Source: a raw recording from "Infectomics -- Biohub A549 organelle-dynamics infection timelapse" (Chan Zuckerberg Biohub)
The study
Live A549 human lung adenocarcinoma cells carrying a fluorescent organelle reporter are imaged in 3D over time on Mantis, a combined label-free and light-sheet microscope, either uninfected or with Zika or dengue virus. With this marker, 12 fields are uninfected controls and 12 received dengue virus.

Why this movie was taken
It is one field of a systematic collection, not chosen for any event. Dengue virus was given at MOI 5. Top panel: light-sheet fluorescence, green = TOMM20 (mitochondria). The archive lists a viral sensor (magenta), but this well shows only background there, so its cells appear to lack it; no channel reports which cells are infected. Bottom panel: label-free phase of the same field, one plane. There are 50 frames, 28 min apart, from 4.5 h to 27.37 h after infection (taking the archive's 'hours post perturbation' as the first frame); 0.189 µm per pixel. Fluorescence is a projection that may not span the cells' whole depth, reduced in size, with gamma 0.7 and fixed contrast; the brightest parts can saturate. Bleaching, drift and focus are uncorrected. Other fields of this well may overlap it, so they are not independent replicates.

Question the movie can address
Do the mitochondrial signal and the cells' appearance in phase change over these hours after dengue virus was added, and if so how, compared with uninfected fields?

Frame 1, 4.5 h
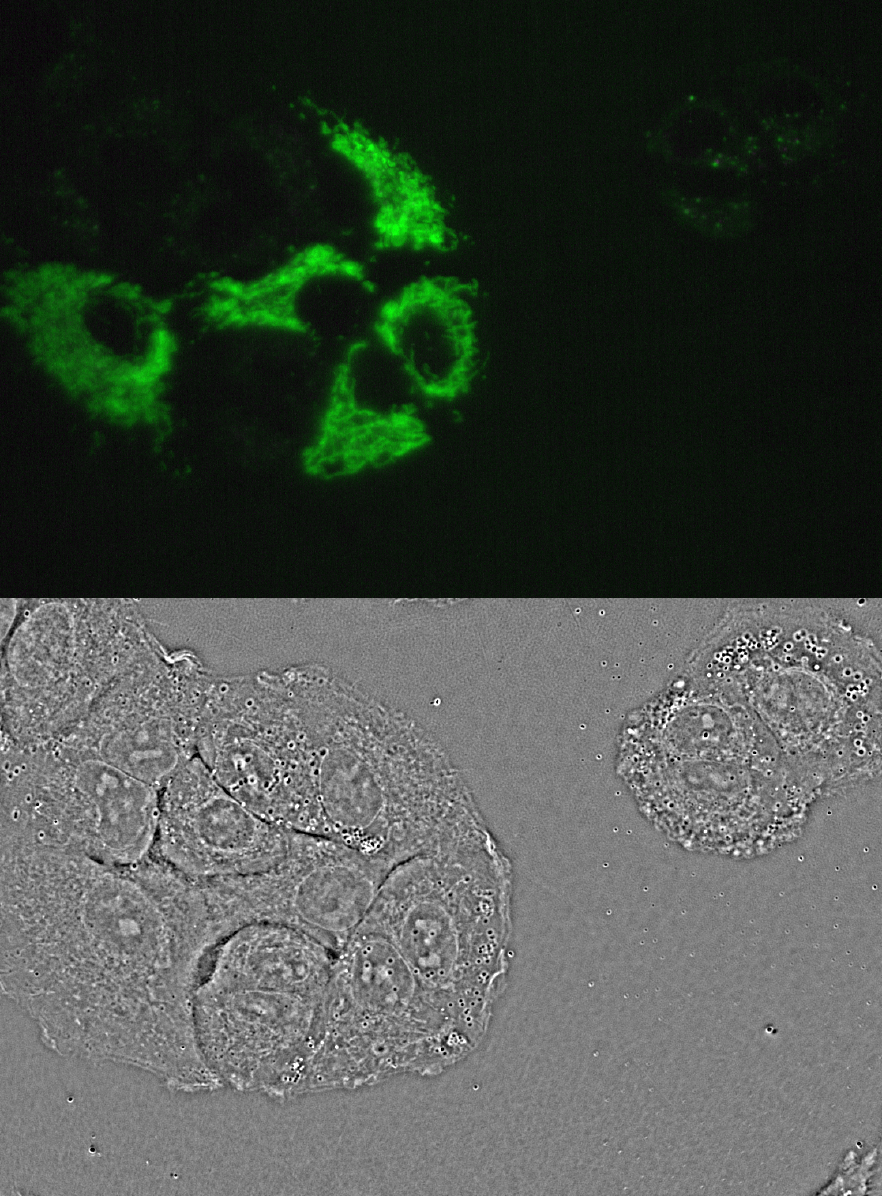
A549 cells grow as epithelial islands, and here about twelve sit tightly packed in one colony, with a smaller cluster of about three nearby. TOMM20, a receptor of the outer-membrane import complex, brings nuclear-encoded proteins into mitochondria, so its reporter outlines the organelle but does not measure respiration. Mitochondria continually fuse, divide and travel along microtubules. Dengue virus replicates on remodelled ER membranes that touch mitochondria. In other work its NS4B protein elongated mitochondria, while in A549 cells its protease cut mitofusins, impaired fusion and favoured short mitochondria (PMC4696832), so either direction is plausible here.

At 4.5 h the colony looks healthy: cells are spread and flat, with intact nuclei, distinct nucleoli and close junctions. Five cells express the reporter strongly. In the most resolvable ones, mitochondria form interlinked threads around the nucleus, thinning toward the edge; in the densest cell they merge into a haze that cannot be resolved. Their dim neighbours surely have mitochondria too, but probably express little reporter. Faint dots in the small cluster could be weak reporter or autofluorescent lysosomes. That cluster is also rich in round, refractile vesicles, probably lipid droplets or endolysosomes. At this hour virus has probably entered and begun translation, but nothing here identifies an infected cell, and this is only the baseline.

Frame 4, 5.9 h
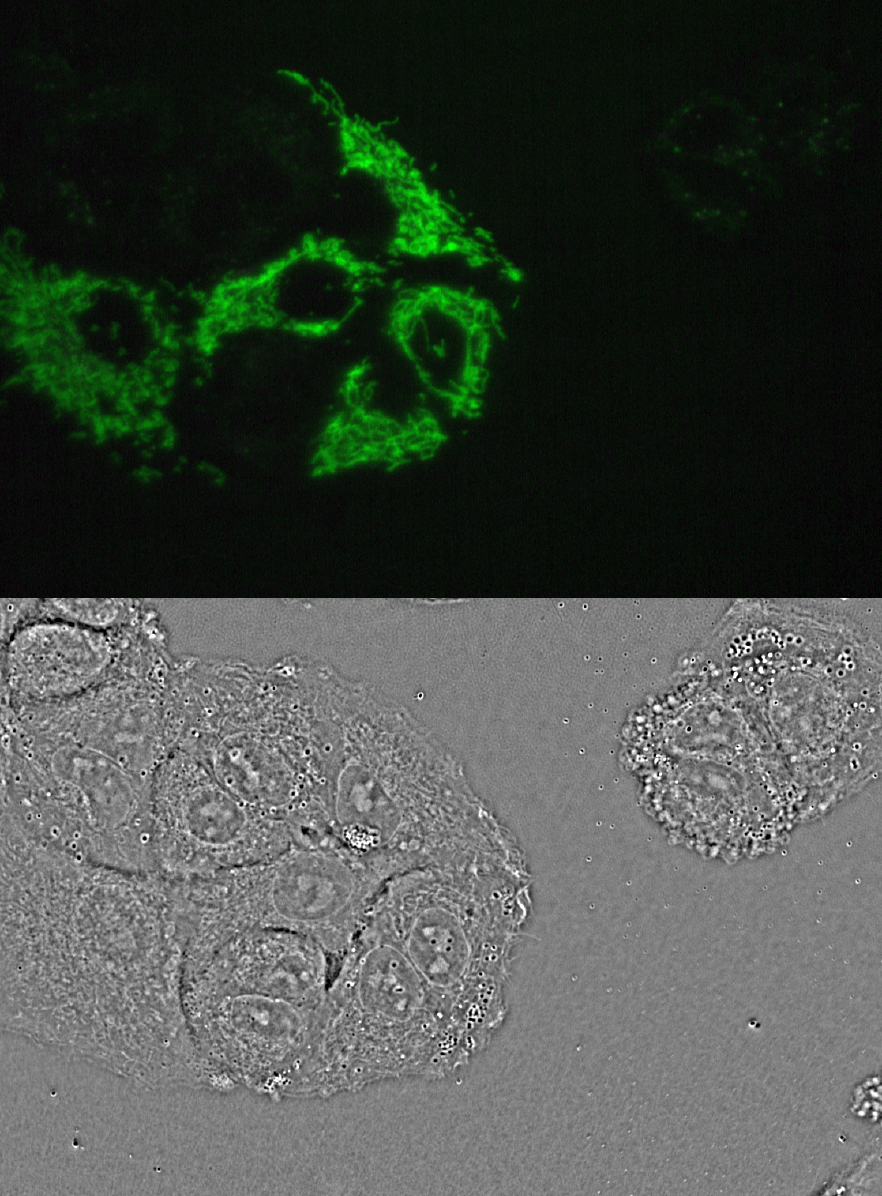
One cell at the colony's outer corner appears to divide: it rounds up by 5.0 h, becomes knobbly and blebbed at 5.4 h, then re-spreads by 5.9 h with what look like two nuclei there. Rounding and recovery within about an hour fit mitosis better than death, although no chromosome marker confirms it. At least this cell therefore still seems to be cycling; whether it carries virus is unknown.

The TOMM20-positive mitochondria keep remodelling without a common shift toward fragmentation or elongation. In the colony-edge cell they extend in strings along the margin, probably carried along microtubules as the cell spreads. The triangular network loosens and tightens between frames, as ordinary motility, fusion and fission would produce. The densest cell's haze now resolves into many short threads and its signal dims; flattening may contribute, but focus could too, so this is not evidence of mitochondrial loss. The vesicle-rich cluster persists with a knobbly border.

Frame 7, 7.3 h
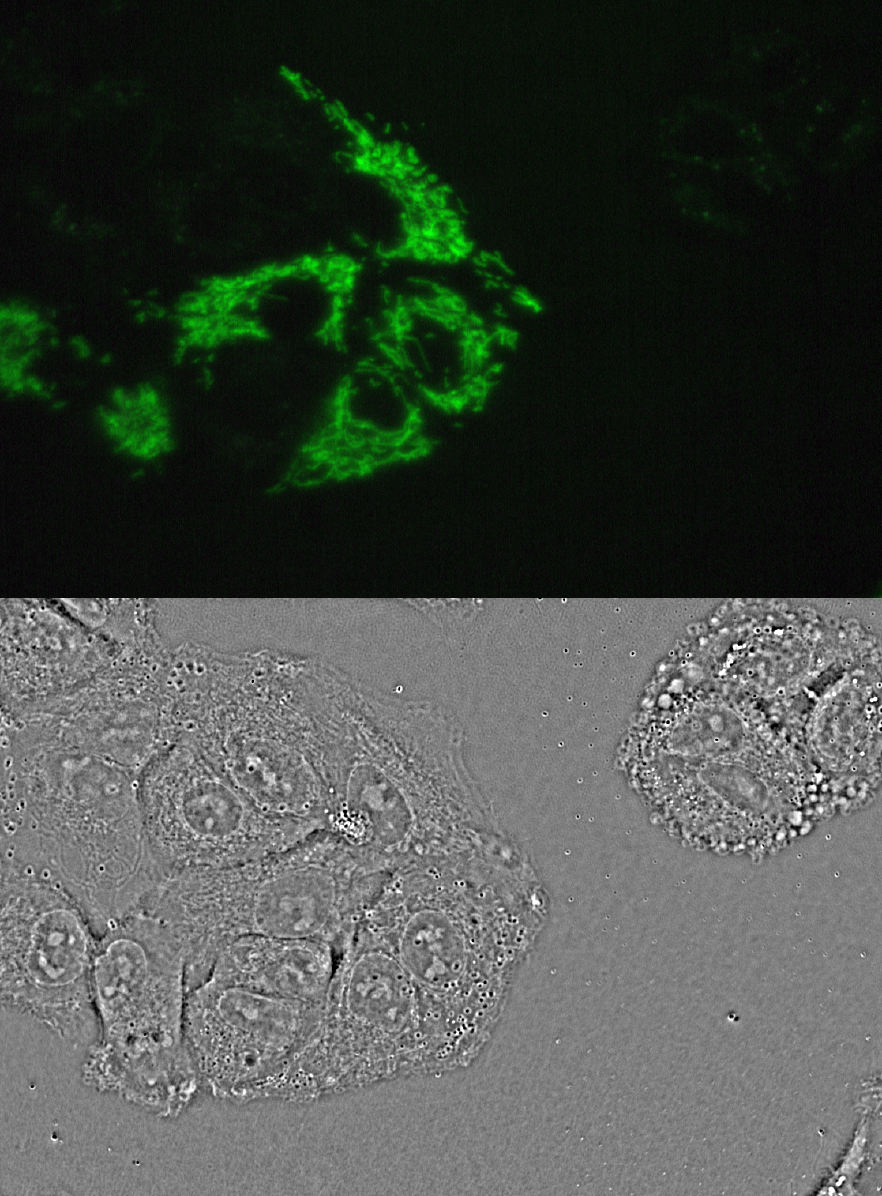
The large, mitochondria-rich cell at the colony's free edge divides. At 6.4 h it has let go of its neighbours and rounded up, with fine retraction fibres still fringing it. By 6.8 h there are two cells in its place, and by 7.3 h both have a nucleus with nucleoli and are re-spreading, one pushing a ruffled edge onto open substrate.

Its TOMM20-positive mitochondria become short, separate pieces scattered through the rounded cell, and both daughters inherit some. In other cells, CDK1 activates the fission protein Drp1 at mitosis, which helps share mitochondria out. This fragmentation is therefore best explained by division rather than dengue. The smaller signal area partly reflects rounding, with the projection perhaps missing the taller cell's depth.

In the vesicle-rich cluster, another cell rounds at 6.8 h and two seem to replace it, probably a further division. Non-dividing cells keep threaded networks, so no common virus-like shift is visible yet.

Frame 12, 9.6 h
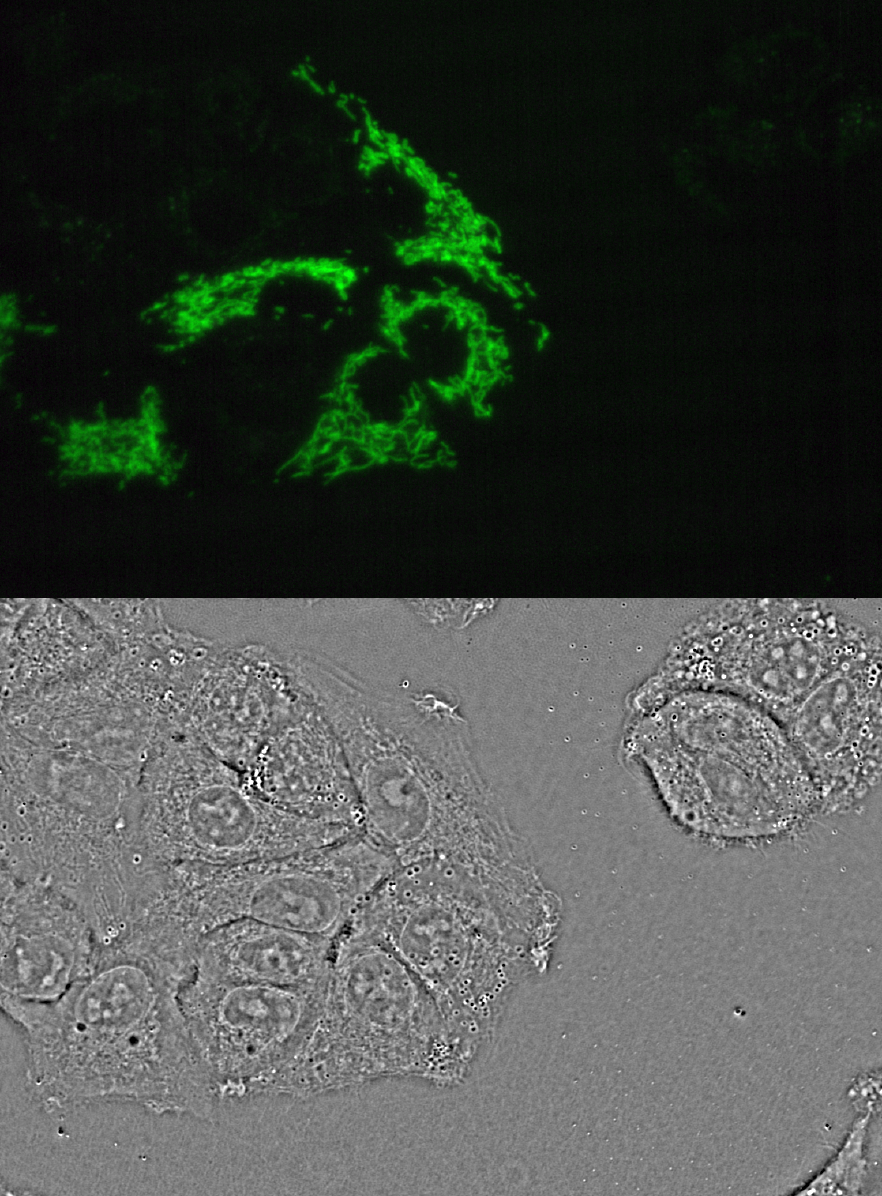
The colony is still proliferating: a cell on its upper side is flat at 8.2 h, rounded at 8.7 h, replaced by two round cells at 9.2 h and largely flattened again by 9.6 h. It carries almost no TOMM20 reporter, so its mitochondria cannot be followed. With dengue at MOI 5 most cells probably met virus, yet mitosis goes on; that does not show these cells are uninfected.

The ruffling cell at the lower edge, probably a daughter of the 6.4–6.8 h division, spreads into a broad, thin sheet. Its compact TOMM20 patch widens with it and resolves into threads, as expected if mitochondria refuse after mitosis and follow microtubules outward. In the two adjacent free-edge cells, long threads persist but draw away from the shared border, a repositioning rather than fragmentation.

In the small cluster, two nuclei now lie inside one smooth outline: tightly apposed sisters or a binucleate cell after failed cytokinesis. Fewer vesicles show there, though one phase plane could miss some.

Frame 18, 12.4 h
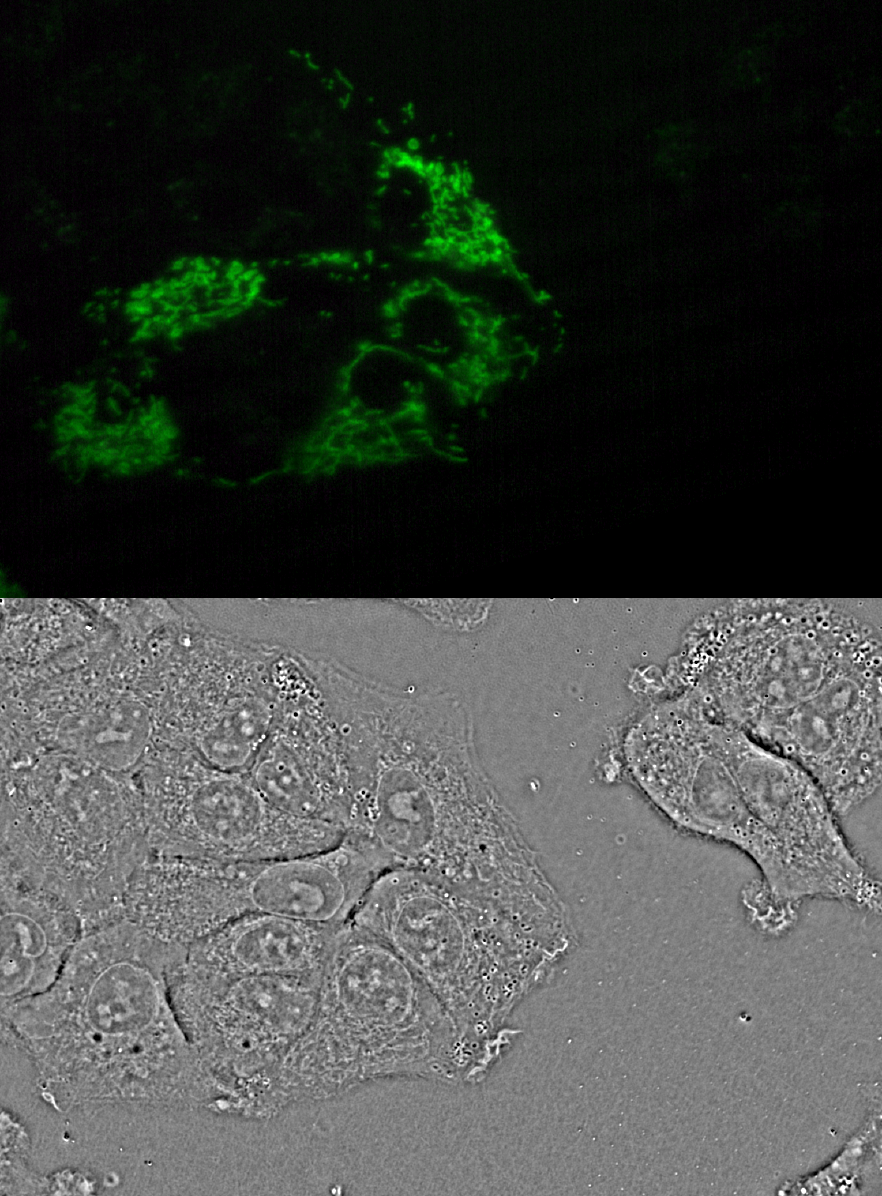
The colony spends this interval spreading rather than dividing: I see no clear mitotic rounding. The two upper cells left by the recent division finish flattening, and the upper free-edge cell pushes a broad, thin lamella over open substrate. Its TOMM20-positive mitochondria leave their long marginal crescent and gather beside the nucleus, while short, separate pieces stay scattered in the thin arm from about 10.6 h. In the neighbouring elongated cell, they collect at one side of the nucleus and look shorter and stubbier by 11.5–12.4 h.

The two lower free-edge cells still carry long, curved threads, so any shortening is cell-specific. Local fission or retraction as the cells reshape could explain it; a dengue effect is possible but unproven. The dimmer, hazier signal at 12.4 h appears abruptly and is probably focus.

In the small cluster, the two-nucleus cell elongates and ruffles at its ends with no border between its nuclei, strengthening the binucleate interpretation.

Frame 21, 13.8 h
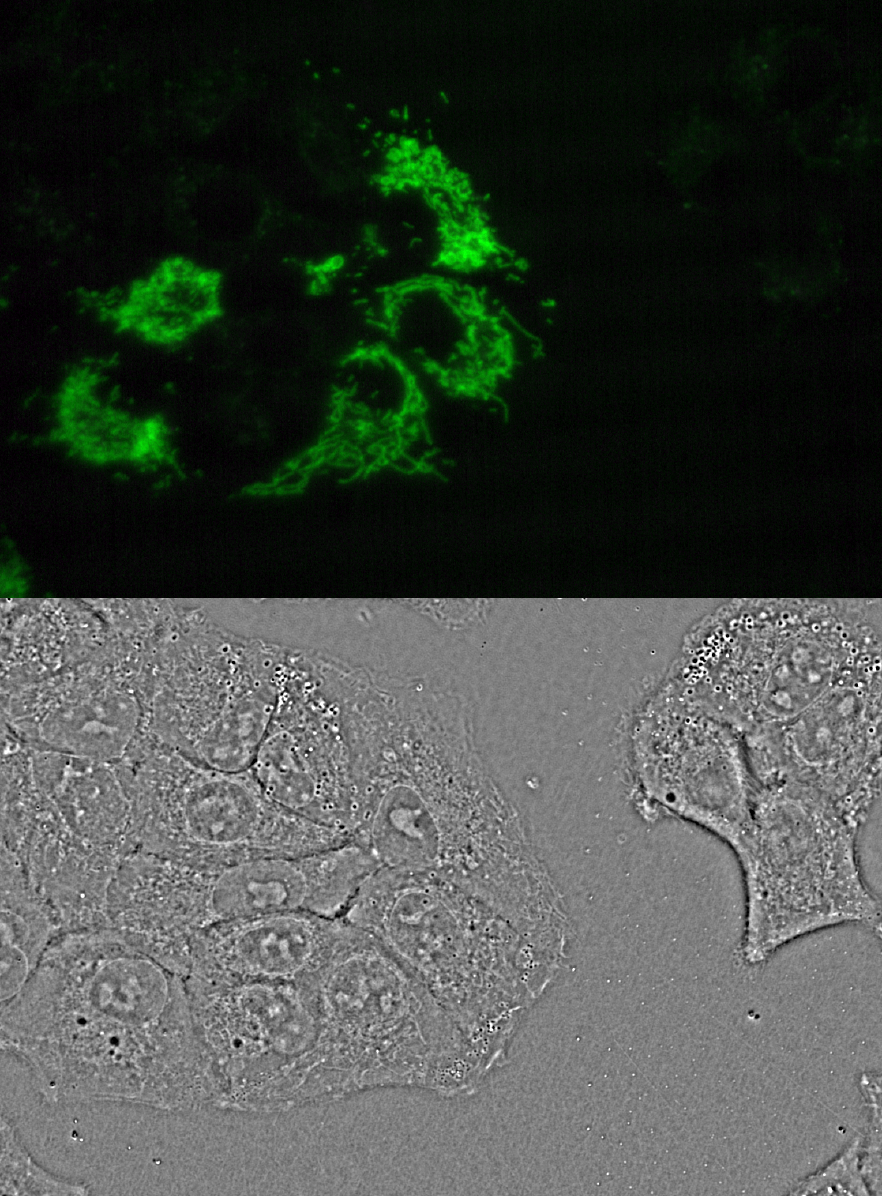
The elongated cell's nucleus migrates toward its main mass of mitochondria, about 7 µm between 12.9 and 13.8 h, as its TOMM20-positive mitochondria divide into two pools. A thin strand alongside the nucleus still links them at 12.9 h but breaks up by 13.4 h, leaving a small clump at the far end while the main mass compacts by 13.8 h. The moving nucleus probably pushes or draws this mass together; rearranged microtubule transport and local fission could contribute. Ring-shaped mitochondria appear in the clump at 13.4 h and also in the upper free-edge cell. In other work such rings accompany stress, but curled healthy mitochondria can look alike, and uninfected cells in this experiment show them too.

The lower free-edge cells keep long, interlinked threads that wrap their nuclei, and one sends a tapered bundle along the colony margin. The network is therefore not collapsing everywhere, and infection need not explain the cell-to-cell differences. The sharper, brighter signal supports focus as the cause of the 12.4 h haze.

In the small cluster, the paired nuclei move apart and a cleft appears beside them, so my binucleate reading weakens; they may be sister cells. I see no mitosis or death.

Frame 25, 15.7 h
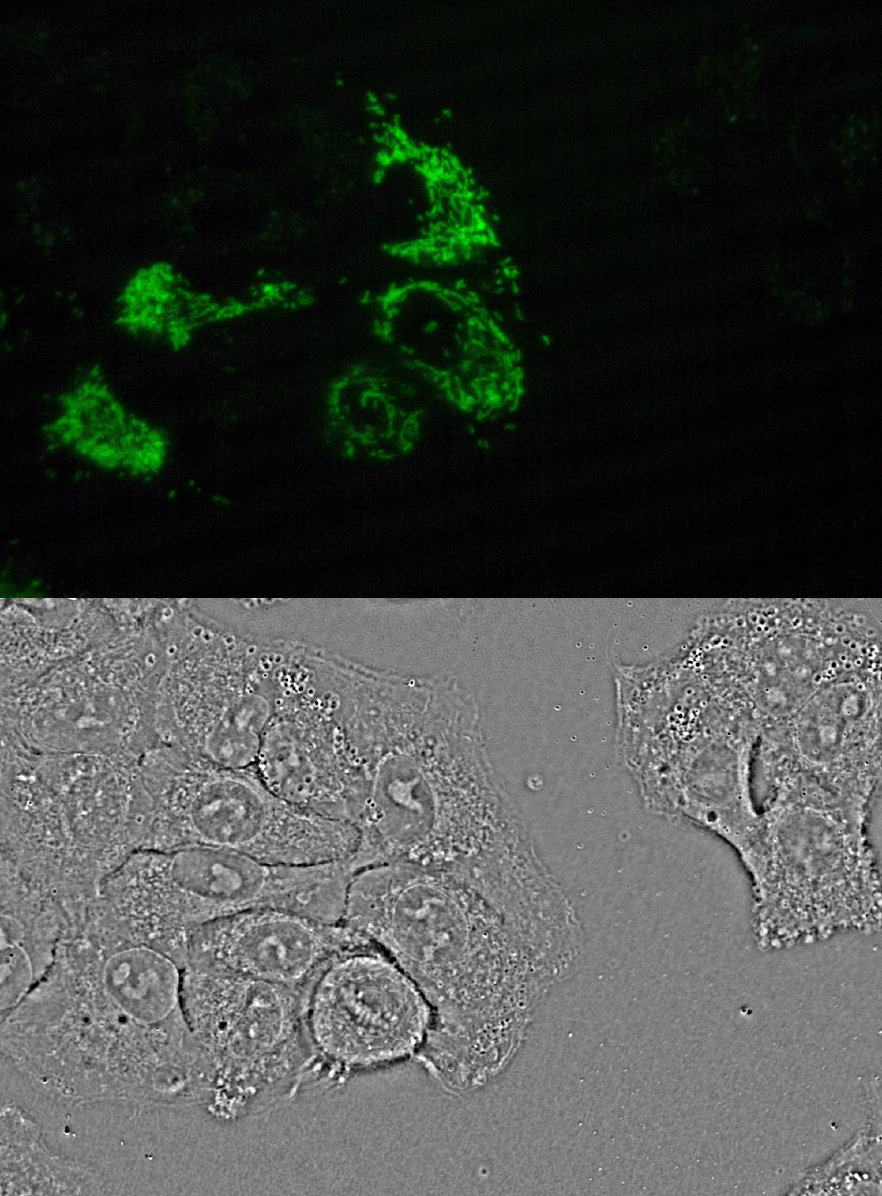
The colony is still proliferating: the lower free-edge cell with the long tapered bundle enters mitosis. At 15.2 h it is still flat; by 15.7 h it has rounded, retraction fibres anchor it to the substrate, and a bar across its centre looks like a metaphase plate. Its interlinked TOMM20-positive threads have become short, curved pieces around that plate, again fitting mitotic fission and rounding rather than dengue; its dimmer signal may reflect missed depth.

In the elongated cell, the two mitochondrial pools rejoin. A strand grows from the main mass at 14.8 h and by 15.2–15.7 h reaches the far clump, running beside a nucleus that has now shifted about 15 µm from its 12.4 h position. The split was therefore reversible, probably reflecting the travelling nucleus, microtubule transport and fission–fusion balance.

In the upper free-edge cell, beads and rings line the nucleus at 14.8 h, but short rods and threads dominate by 15.7 h, weakening a lasting-stress reading. In the small cluster, the cleft opens into a clear gap, further favouring separate cells. I see no death.

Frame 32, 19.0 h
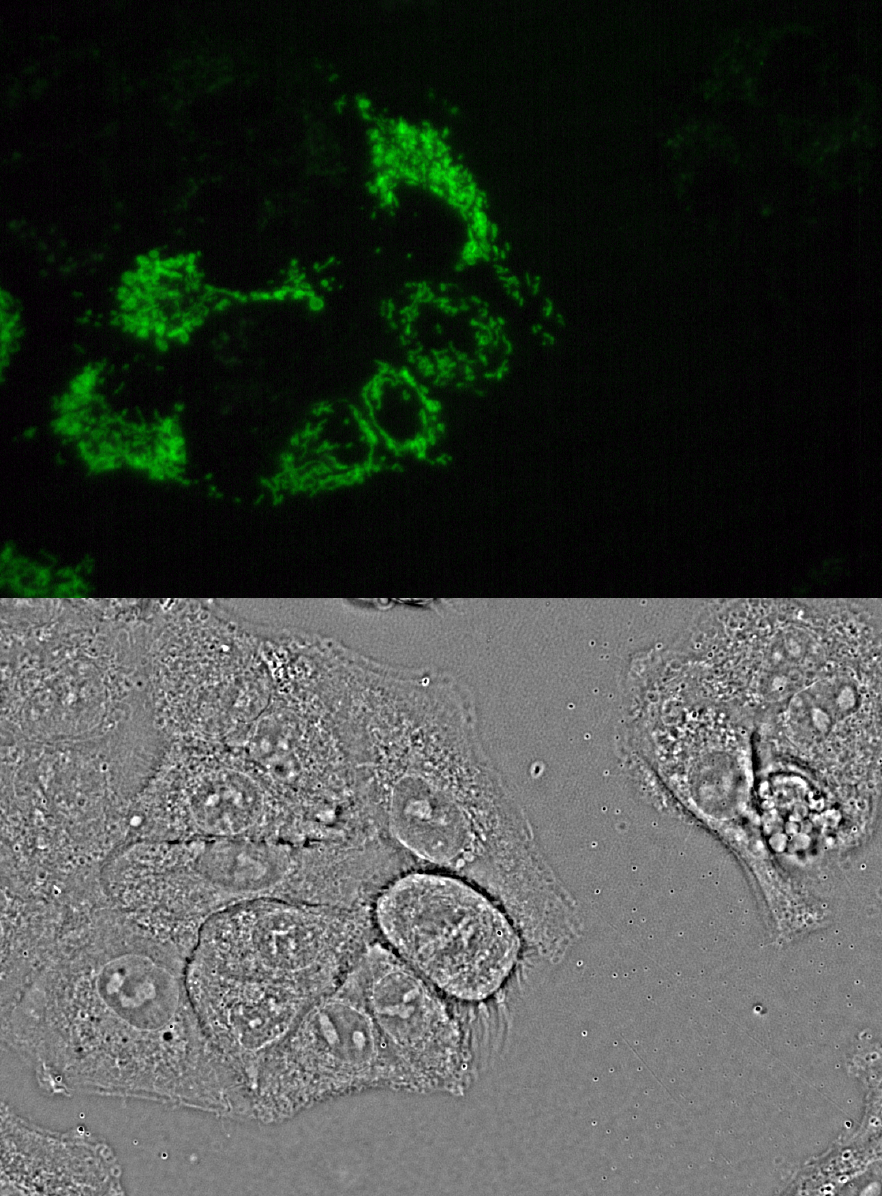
The small cluster loses its first cell, apparently to death. At 18.5 h the lower cell is flat with a visible nucleus; by 19.0 h a shrunken mass of refractile blebs has replaced it. This fits apoptosis, although an unusually blebby mitosis cannot yet be excluded. Dengue could have triggered it, but one cell without a death or infection marker cannot show that, and its reporter is too weak to reveal mitochondrial changes.

The main colony keeps dividing. The metaphase cell has split by 16.2 h, and its daughters settle side by side with nucleoli evident by 16.6 h. Their TOMM20-positive mitochondria re-form long threads around both nuclei, so mitotic fragmentation reverses within about an hour, probably as Drp1 activity falls and fusion resumes. The neighbouring free-edge cell rounds between 18.5 and 19.0 h, its threads becoming short pieces, probably entering mitosis itself. The elongated cell keeps its two pools joined by a thinning strand. I see no shared virus-like mitochondrial shift.

